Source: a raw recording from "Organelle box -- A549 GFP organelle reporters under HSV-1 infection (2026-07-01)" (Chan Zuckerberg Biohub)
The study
Live A549 human lung adenocarcinoma cells, each well carrying one GFP-tagged organelle marker, are left uninfected or infected with mCherry-tagged herpes simplex virus 1 (HSV-1) at MOI 3 and imaged on a spinning-disk confocal.

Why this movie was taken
It is one of 9 uninfected control fields (well A2) for the chromatin marker, for comparison with 16 infected fields (well B2). Nobody chose it for what it shows, so it may be uneventful. Four panels of one field: top left, GFP-tagged H2BC21 (chromatin), maximum projection that may not span the cells' whole depth; top right, label-free phase, one plane; bottom left, the virus's mCherry channel, one plane (no virus was added to this well); bottom right, Hoechst (DNA), one plane. Seven frames, at 0, 3, 6, 9, 12, 15 and 18 h after virus was added to the infected wells; 0.351 µm per pixel. Cells can move, divide or detach unseen between frames. Fluorescence has fixed contrast and gamma 0.7; the brightest parts can saturate. Bleaching, drift and focus are uncorrected. Fields of one well may overlap and are not independent replicates.

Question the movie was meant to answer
Without virus, how do the chromatin marker, nuclei and cells look over 18 h, and what, if anything, changes?

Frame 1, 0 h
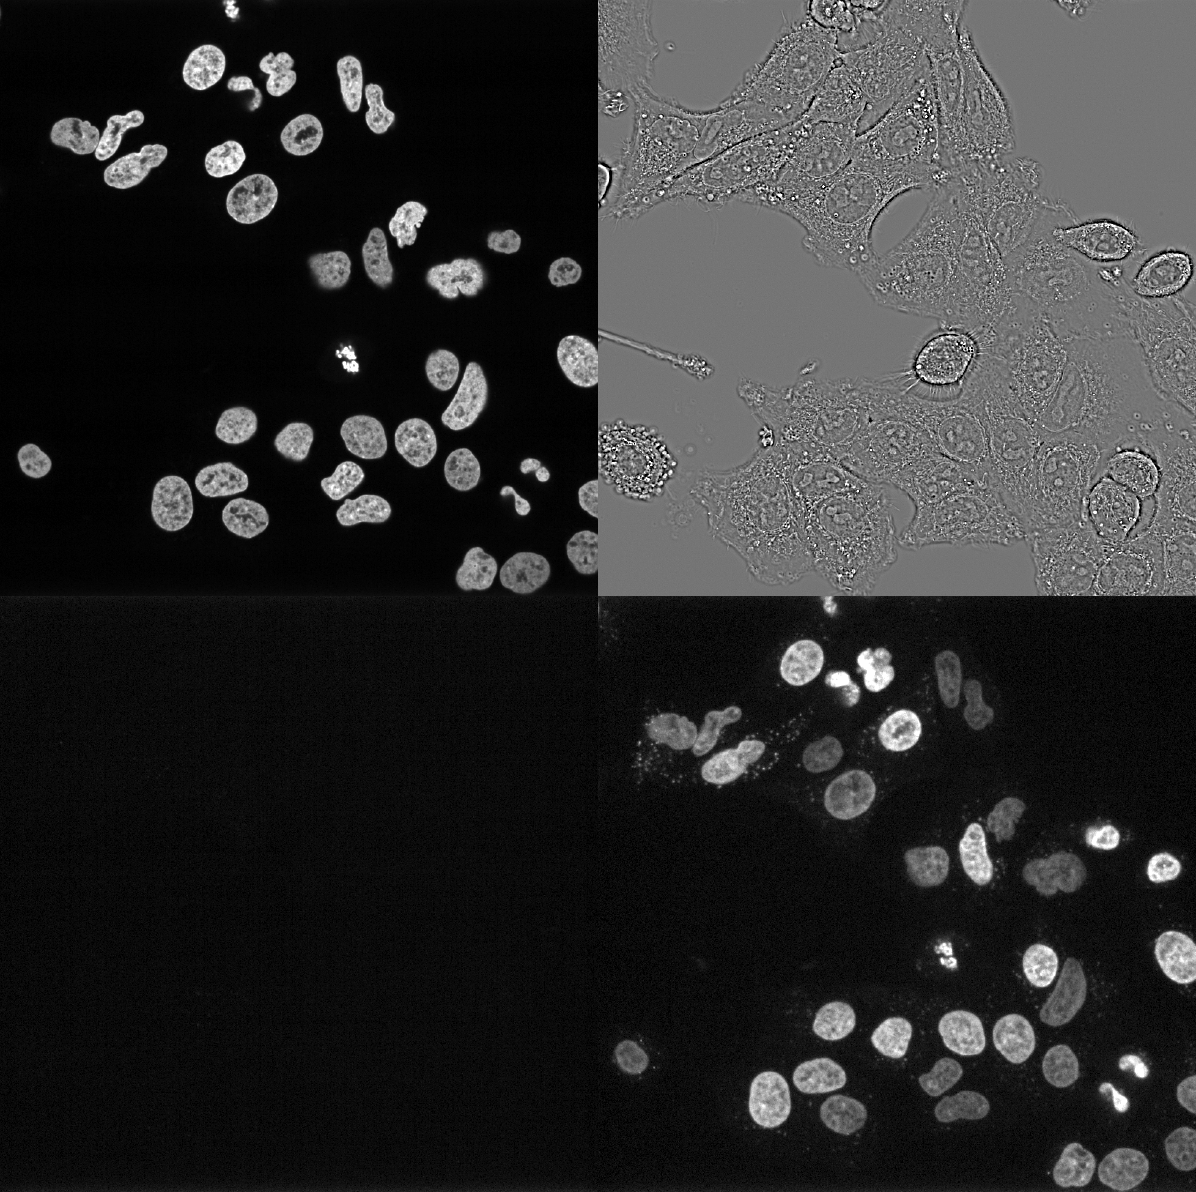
These A549 cells, an epithelial lung cancer line, carry GFP on histone H2BC21, so the signal reports how DNA is packed on nucleosomes. In a cycling cell, chromatin stays open in interphase, condenses into chromosomes at mitosis and reopens in the daughters. HSV-1 replicates in the nucleus and in other work pushes host chromatin to its edge (PMC5378911); this uninfected well shows what nuclei do without that pressure, and the mCherry channel is accordingly blank.

Most cells are in interphase, spread in contact with neighbours around cell-free gaps, their chromatin finely mottled and excluded from dark areas that are probably nucleoli. Several nuclei are lobed or indented, so irregular shape is part of the uninfected baseline. One rounded cell, still tethered by retraction fibres, holds compact, intensely bright chromatin clumps. It is probably mitotic, although the clumping leaves apoptosis possible. A second condensed chromatin mass, in a rounded cell cut off by the top edge, poses the same question. Two touching round cells with small, bent, Hoechst-bright nuclei may be recent daughters, or stressed cells.

Hoechst brightness varies between nuclei without matching H2B. DNA content may contribute, but uneven dye uptake or efflux is likely too, since a Hoechst-exporting minority of A549 cells is enriched for the transporter ABCG2 (PMC6000669); single-plane Hoechst against projected GFP also complicates the comparison.

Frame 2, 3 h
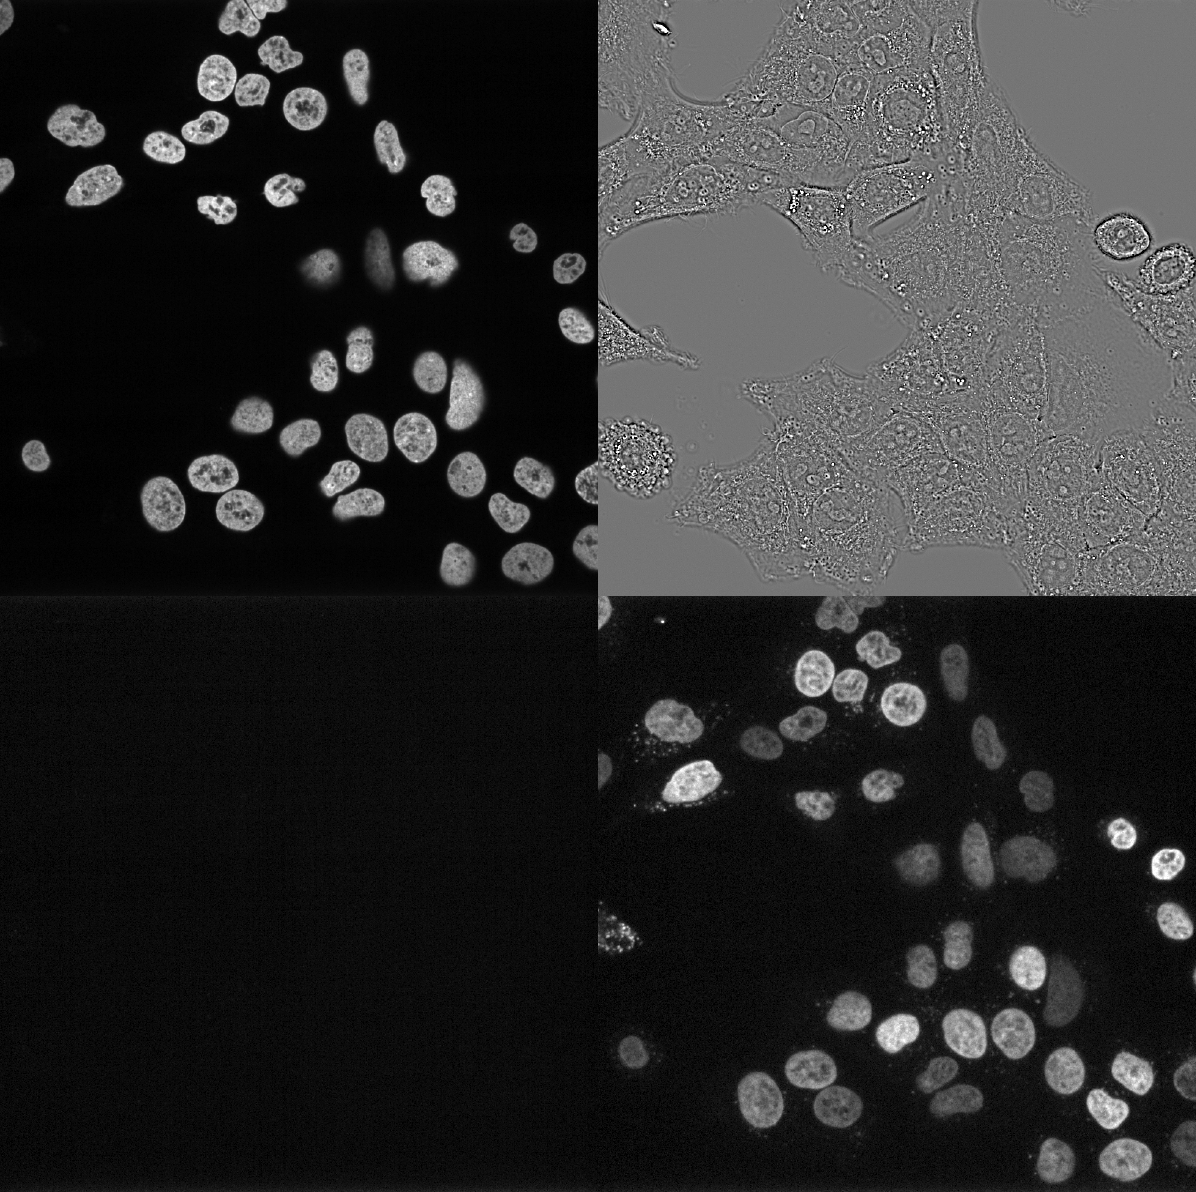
The population is proliferating, and two ambiguities from 0 h now resolve. Where the rounded cell held condensed chromatin, two smaller nuclei sit side by side with mottled interphase chromatin in flat cells. It was almost certainly mitotic rather than apoptotic, and completed division within 3 h. The condensed mass at the top edge has likewise given way to two adjoining, lobed interphase nuclei, probably its daughters. The touching round cells have also respread, and their small, bent nuclei have enlarged and filled out. They were most likely recent daughters, not stressed cells: chromatin decondenses and nuclei swell by nuclear import as G1 begins.

Near the upper gap, a large oval nucleus is no longer evident, and two compact, irregular nuclei lie nearby in adjoining cells, possibly daughters of a division between frames; cell movement makes that uncertain.

By contrast, two isolated cells at the right have become rounder, yet their small Hoechst-bright nuclei keep dark interior areas and show no chromosomes, so rounding alone does not mark mitosis. Their state is unclear. Some H2B blurring and dimming in central nuclei probably reflects focus, since Hoechst still outlines them.

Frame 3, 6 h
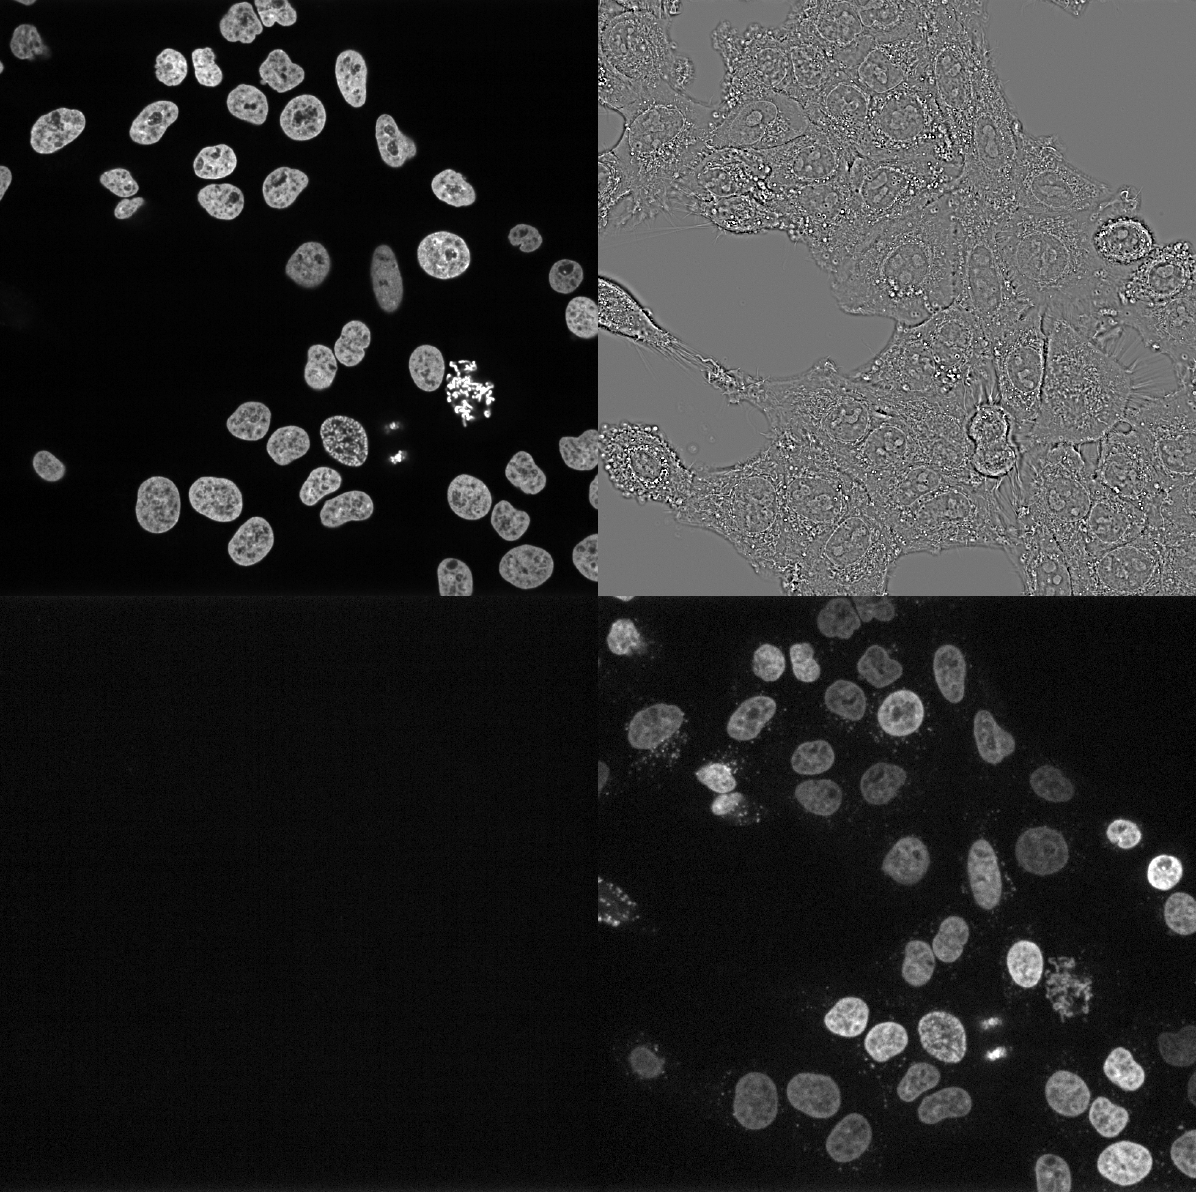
Several cells are now moving through mitosis, each caught at a different stage. One nucleus has resolved into fine condensed grains and threads within an intact outline, as in prophase. Beside it, a cell pinched at its middle and anchored by retraction fibres holds two compact chromatin masses, so its chromosomes have separated and cytokinesis is under way (late anaphase or telophase). Nearby, the large, Hoechst-dim nucleus of 3 h has been replaced by scattered rod-like chromosomes without a nuclear boundary, probably prometaphase after envelope breakdown. That cell is still broad and flat, with fibres at one edge, so rounding may be lagging; delayed or abnormal mitosis is possible.

Other divisions finished between frames. Near the large gap, two small nuclei with Hoechst-positive cytoplasmic puncta are probably daughters of the bright, puncta-bearing nucleus no longer found nearby. Near the top of the sheet, two smaller, similarly bright nuclei (about 120–130 µm² each) have replaced one oval nucleus of about 190 µm².

The two isolated cells keep small, intact nuclei, which weakens mitosis as the reason they rounded. Central nuclei have regained crisp H2B texture, supporting focus as the cause of their earlier blur.

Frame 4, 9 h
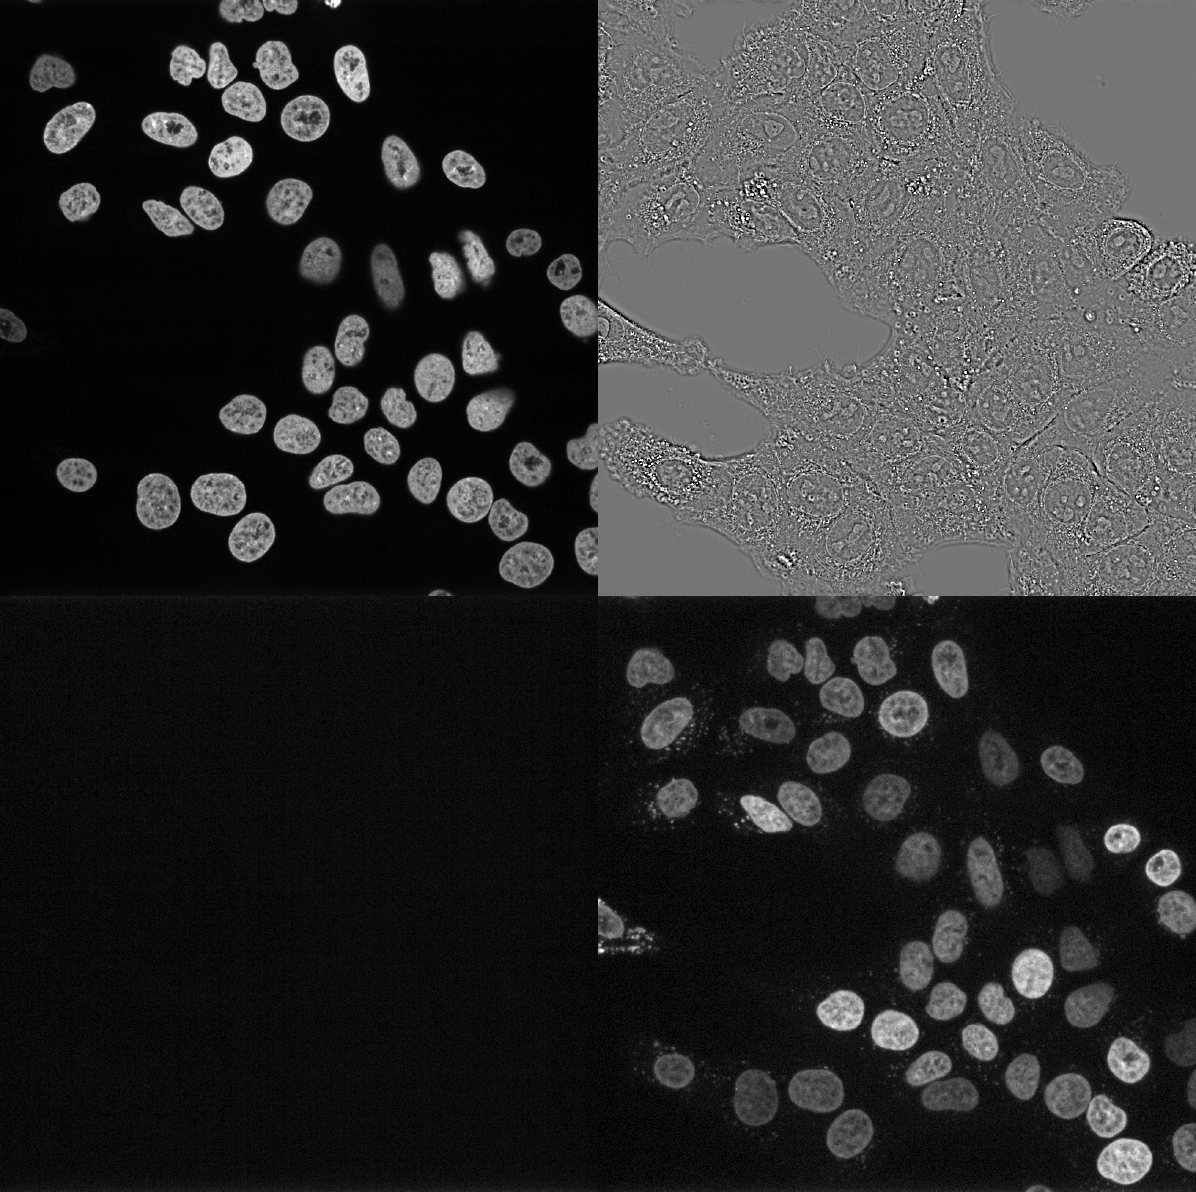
All the mitoses caught at 6 h have finished, and the cells are back in interphase. Where the prophase and dividing cells sat, four small nuclei with reopened, mottled chromatin now lie in flat, respread cells, probably two pairs of daughters, though who belongs to whom is uncertain. The broad cell with scattered chromosomes has given way to two similar-sized, Hoechst-dim nuclei without obvious micronuclei, so my suspicion of a delayed or abnormal mitosis is weakened.

Farther up, a large round nucleus has been replaced by two smaller ones, probably after an entire division between frames. These two and the prometaphase cell's daughters remain Hoechst-dim like their parents. Since those parents should have held replicated DNA, dye handling explains the dimness better than DNA content.

The puncta-bearing daughters appear to have migrated apart. The two isolated cells look slightly less round and keep intact nuclei. A compact bright body at the top edge may be another mitosis.

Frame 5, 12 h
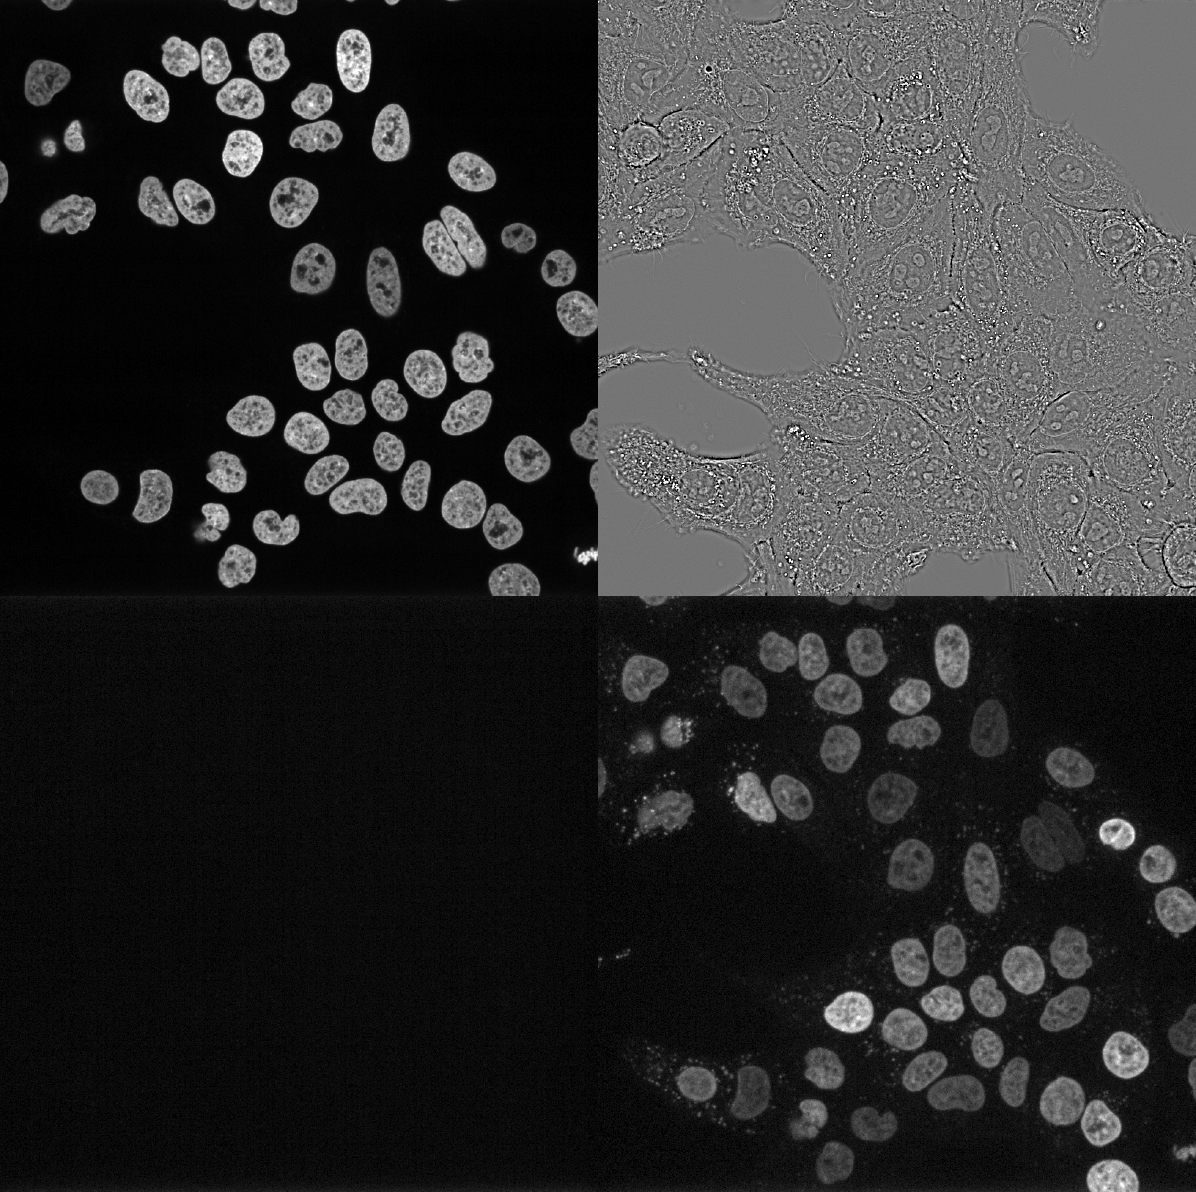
The uninfected cells keep cycling, with several divisions completing unseen between frames. In the lower part of the sheet, two large nuclei have been replaced by four smaller ones, and near the top one large round nucleus by two. All have reopened, mottled chromatin in flat cells, so they have probably reached G1. Several are notched or lobed, likely because envelopes reform around uneven chromosome masses. One has a blurred lobe or fragment beside it; a micronucleus is possible.

At the left, two very small, compact nuclei have replaced a large oval one. One of these cells is still round, so they are probably fresher daughters, though early apoptosis is not excluded. At the right edge, a rounded cell holds intensely bright, condensed chromatin, probably a new mitosis.

The two Hoechst-dim daughters of the large round nucleus seen at 6 h now lie flank to flank. A fine line between them may be a new cell border, though a single plane cannot exclude failed cytokinesis. The prometaphase cell's daughters lie lower, with a visible border between them; one is oval and the other lobed. The two isolated cells have flattened and keep intact nuclei, so their rounding was reversible.

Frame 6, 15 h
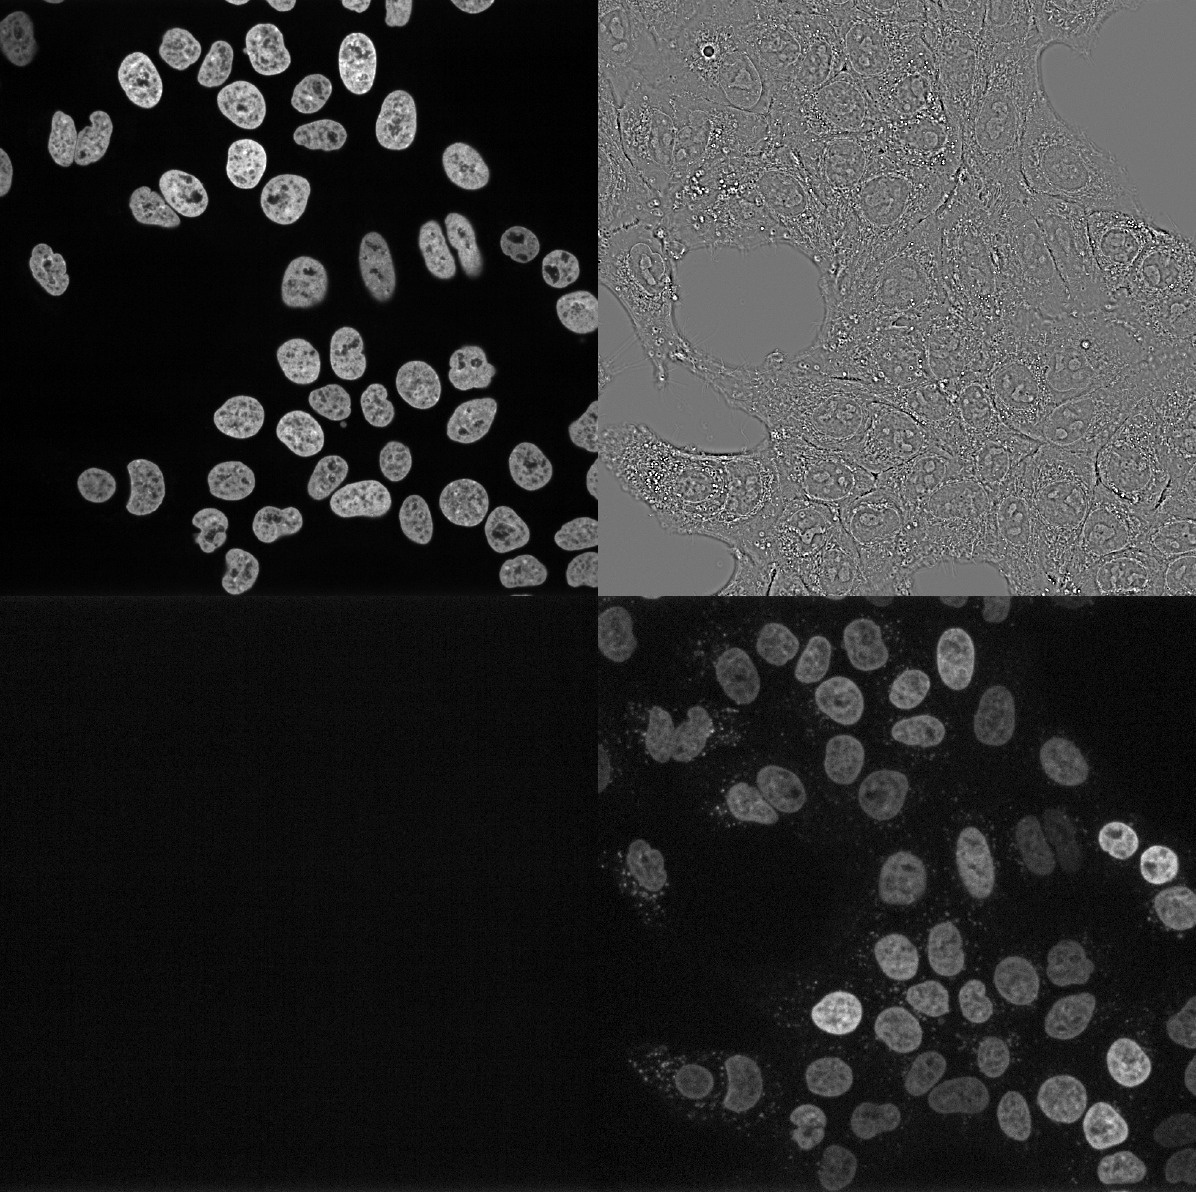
The sheet is turning recent mitoses into interphase cells and spreading into free space. At the left, the two tiny, compact nuclei of 12 h appear to have become larger, mottled, side-by-side nuclei in flat cells, making early apoptosis unlikely. At the right edge, two Hoechst-dim interphase nuclei have replaced the condensed chromosomes, most likely daughters of a completed division. No mitotic figure is evident now, although 3 h sampling could miss several.

Growing G1 nuclei probably unfold unevenly: one notched daughter nucleus is now a smooth oval, while nearby nuclei stay lobed. The suspected micronucleus still looks like part of a deeply indented nucleus. A separate H2B-positive dot, about 2 µm across and not evident at 12 h, now lies just beside another nucleus. It also stains faintly with Hoechst, so it contains DNA and is more likely a micronucleus than loose debris.

A cell with a lobed nucleus and Hoechst puncta has migrated into the left gap, helping enclose a rounded hole, probably by lamellipodial crawling. The Hoechst-dim daughters of the round nucleus stay side by side, but a clear line now runs between them and beyond their ends, so cytokinesis probably succeeded.

